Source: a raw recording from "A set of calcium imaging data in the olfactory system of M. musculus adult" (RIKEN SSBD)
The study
In vivo two-photon calcium imaging of the adult mouse olfactory system, from sensory neurons to mitral/tufted (M/T) cells. The experiments compare activity during nasal airflow (natural breathing, artificial sniffing or continuous flow) and during odors at several dilutions.

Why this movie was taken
It is one of a series of short scans of the dorsal bulb in an anesthetized mouse, recording ongoing activity of M/T cell dendrites in glomeruli with GCaMP3 (brighter when calcium rises). No odor is listed; airflow condition and sniff times are unknown. Both panels show the same 509 x 509 µm field, 1.99 µm per pixel. Left: gray fluorescence, lightly smoothed. Right: dF/F after 5 µm blur; black no change, red to yellow to white increases, blue to cyan decreases. There are only 3 frames, 0.429 s apart (0.0 to 0.9 s), too slow to resolve sniffs; flicker or banding may be aliasing. The dF/F baseline is the mean of these same frames, so it is not a resting level and rises and falls are relative. Motion, bleaching and detector offset are not corrected. No structures are labelled.

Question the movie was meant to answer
Without a listed odor, does M/T dendrite fluorescence change across the field, and if so where, and is it uniform or different between regions?

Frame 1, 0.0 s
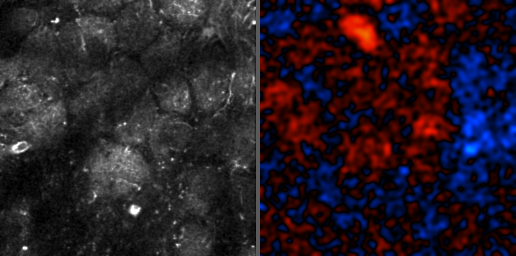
In the olfactory bulb, axons of sensory neurons expressing the same odorant receptor converge on a glomerulus, where they release glutamate onto the apical dendritic tufts of mitral and tufted cells. Periglomerular and short-axon cells shape that drive, and M/T cells carry the output to cortex. Dendritic spikes and synaptic input let calcium into the tufts, and GCaMP3 brightens as it binds calcium. In other work, sensory neurons also respond to the mechanical force of airflow, so breathing alone can drive glomeruli. This scan asks whether M/T tufts change without a listed odor, and whether they do so together.

The tufts form rounded patches of textured neuropil, mostly 60 to 120 µm across, separated by darker borders where unlabelled juxtaglomerular cells probably lie. One lateral expanse is about 130 by 190 µm. Mouse glomeruli typically measure under 100 µm (PMC12686850), so it is probably two or more side by side. Bright threads are probably labelled dendrites, and a ring-shaped profile may be a soma with its nucleus excluding the indicator.

Activity already looks uneven. One upper glomerulus is clearly above its three-frame mean, by about 10% overall. Two patches within the lateral expanse, a smaller central glomerulus and the adjoining part of a large central one are modestly above theirs, while a broad territory on the side opposite the lateral expanse is below, by roughly 4 to 7%. That territory spans several structures, so out-of-phase activity, tissue motion or slow drift could explain it. One frame cannot show whether any tuft is rising or falling.

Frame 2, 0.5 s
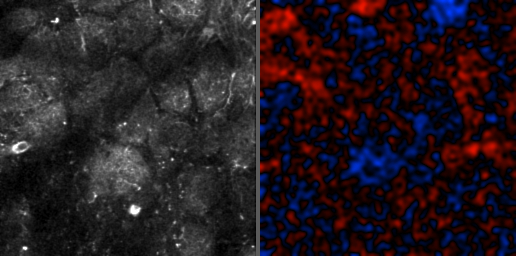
The M/T tufts are changing in different directions, so this is not one shared rise or fall across the bulb. Calcium has probably dropped in the upper glomerulus that stood out before, since its GCaMP3 signal falls to about its mean or slightly below. The large central glomerulus and its smaller neighbour also fall from above their means to below or near them. Meanwhile the broad territory that was low rises, mostly modestly above its mean. A small glomerulus near the lateral expanse and part of that expanse's margin also go from below their means to about 5 to 6% above, while patches deeper in the expanse fall back. A tuft at the upper edge is now elevated while another bright one nearby is depressed.

Opposite changes argue against uniform bleaching. Somata and glomerular borders hold their positions, which weakens lateral motion as an explanation, though a slight focus shift remains possible. Probably glomeruli receive airflow-related or spontaneous drive at different times, with local inhibition shaping each one. In other work, M/T cells of different glomeruli prefer different sniff phases, but one sample per 0.43 s cannot test that here.

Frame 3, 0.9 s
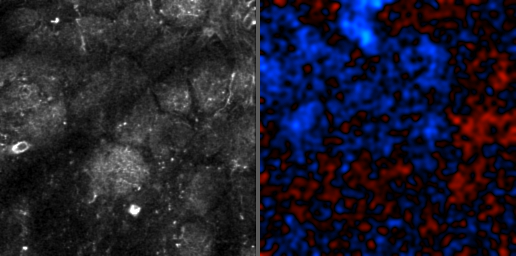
Many M/T tufts in the upper and lateral glomeruli now fall together, probably because excitatory drive has waned or local inhibition has grown. GCaMP3 drops from about 1% above its mean to about 4% below across this territory, including the lateral patch that was raised at 0.5 s. The deepest dip, about 16% below the mean at its core, is in the upper glomerulus that was highest at 0.0 s, so its tufts have fallen at both steps. The dip also takes in the adjoining upper-edge tuft, which was elevated one frame ago. The bright upper-edge glomerulus farther along moves the opposite way, from clearly depressed to near or slightly above its mean. The large central glomerulus returns to about its mean, whereas its smaller neighbour keeps falling. Tufts along the opposite side remain modestly raised.

The glomerulus-sized reversals fit separately timed inputs. The broad decline is less specific: it crosses several glomeruli and the darker tissue between them, so a slight focus shift or blood-volume change could contribute even though landmarks hold position. Uniform bleaching does not explain it, because other regions hold steady or rise. Without a listed odor, fluorescence thus changes unevenly between regions, but three samples cannot establish a rhythm, tie it to airflow, or separate spikes from synaptic input.

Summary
In the olfactory bulb, sensory axons carrying the same receptor excite M/T dendritic tufts within a glomerulus, and local interneurons shape that drive. GCaMP3 in the tufts reports the resulting calcium.

At 0.0 s one upper glomerulus stood well above its three-frame mean, patches of a large lateral expanse (probably several glomeruli) and the central glomeruli were modestly raised, and the territory on the opposite side was low. By 0.5 s the upper and central glomeruli had fallen, the low territory, a small glomerulus near the lateral expanse and an upper-edge tuft had risen, and a bright upper-edge glomerulus had dipped. By 0.9 s that bright glomerulus had recovered and the large central one was back near its mean, while the smaller central one kept falling and many upper and lateral tufts fell together. The deepest dip lies in the upper glomerulus that was highest at 0.0 s, which went from about 10% above its mean to about 10% below within 0.9 s. The opposite territory stayed raised.

Separately timed excitation and inhibition probably explain the glomerulus-sized changes. Lateral movement is negligible, but a focus change or blood-volume effects could contribute to the broad changes.

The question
Partly answered. Fluorescence changes without a listed odor, and unevenly. The upper glomerulus is high at 0.0 s and low at 0.9 s. The bright upper-edge glomerulus dips only at 0.5 s, when the large central one is also low. The opposite-side territory goes from low at 0.0 s to raised at 0.5 and 0.9 s. Because the baseline is the mean of these frames, a rise at one time forces lower values at another, but opposite signs in different regions of one frame are not forced. If each frame is scanned line by line from top to bottom, its upper and lower parts are sampled up to 0.4 s apart. Even so, regions side by side on the same lines moved oppositely: the upper-edge tuft and the bright upper-edge glomerulus at 0.5 s, and the smaller central glomerulus and the opposite territory at 0.0 and 0.9 s. Anesthetized rodents breathe at 2 to 4 Hz (PMC7378796), so each frame interval would span roughly one to two breaths. Three samples cannot establish resting activity, rhythm or phase, and with airflow unknown they cannot separate breathing-driven input from spontaneous activity.

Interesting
1. Upper glomeruli change on different schedules: one falls throughout and is lowest at 0.9 s, an adjoining upper-edge tuft peaks at 0.5 s, and a bright glomerulus about 180 µm from the first is lowest at 0.5 s. They may receive different sensory drive, or inhibit each other through short-axon cells. I am moderately sure of the difference and unsure of the cause. Faster imaging with recorded respiration, nostril occlusion and GABA receptor block would test it.

2. The opposite-side territory changes as a group, crossing several glomeruli and their borders. This could reflect shared airflow drive or neuromodulation. Its fine detail shows no consistent sharpening after 0.0 s, which gives no support for a focus shift but does not exclude a small one. Confidence in a neural cause is low. Volumetric imaging with a calcium-insensitive red marker would separate these.

3. One probable soma is ring-shaped, while another bright, compact body about 20 µm across looks filled, and neither shows a clear change. The filled one could be a cell with GCaMP3 in its nucleus, since nuclear filling with related indicators accompanies altered physiology in cortical neurons (PMC9699699), or simply a soma cut off-centre; display saturation may also hide its interior. Confidence is low. A z-stack with a nuclear stain and odor-response tests would help.

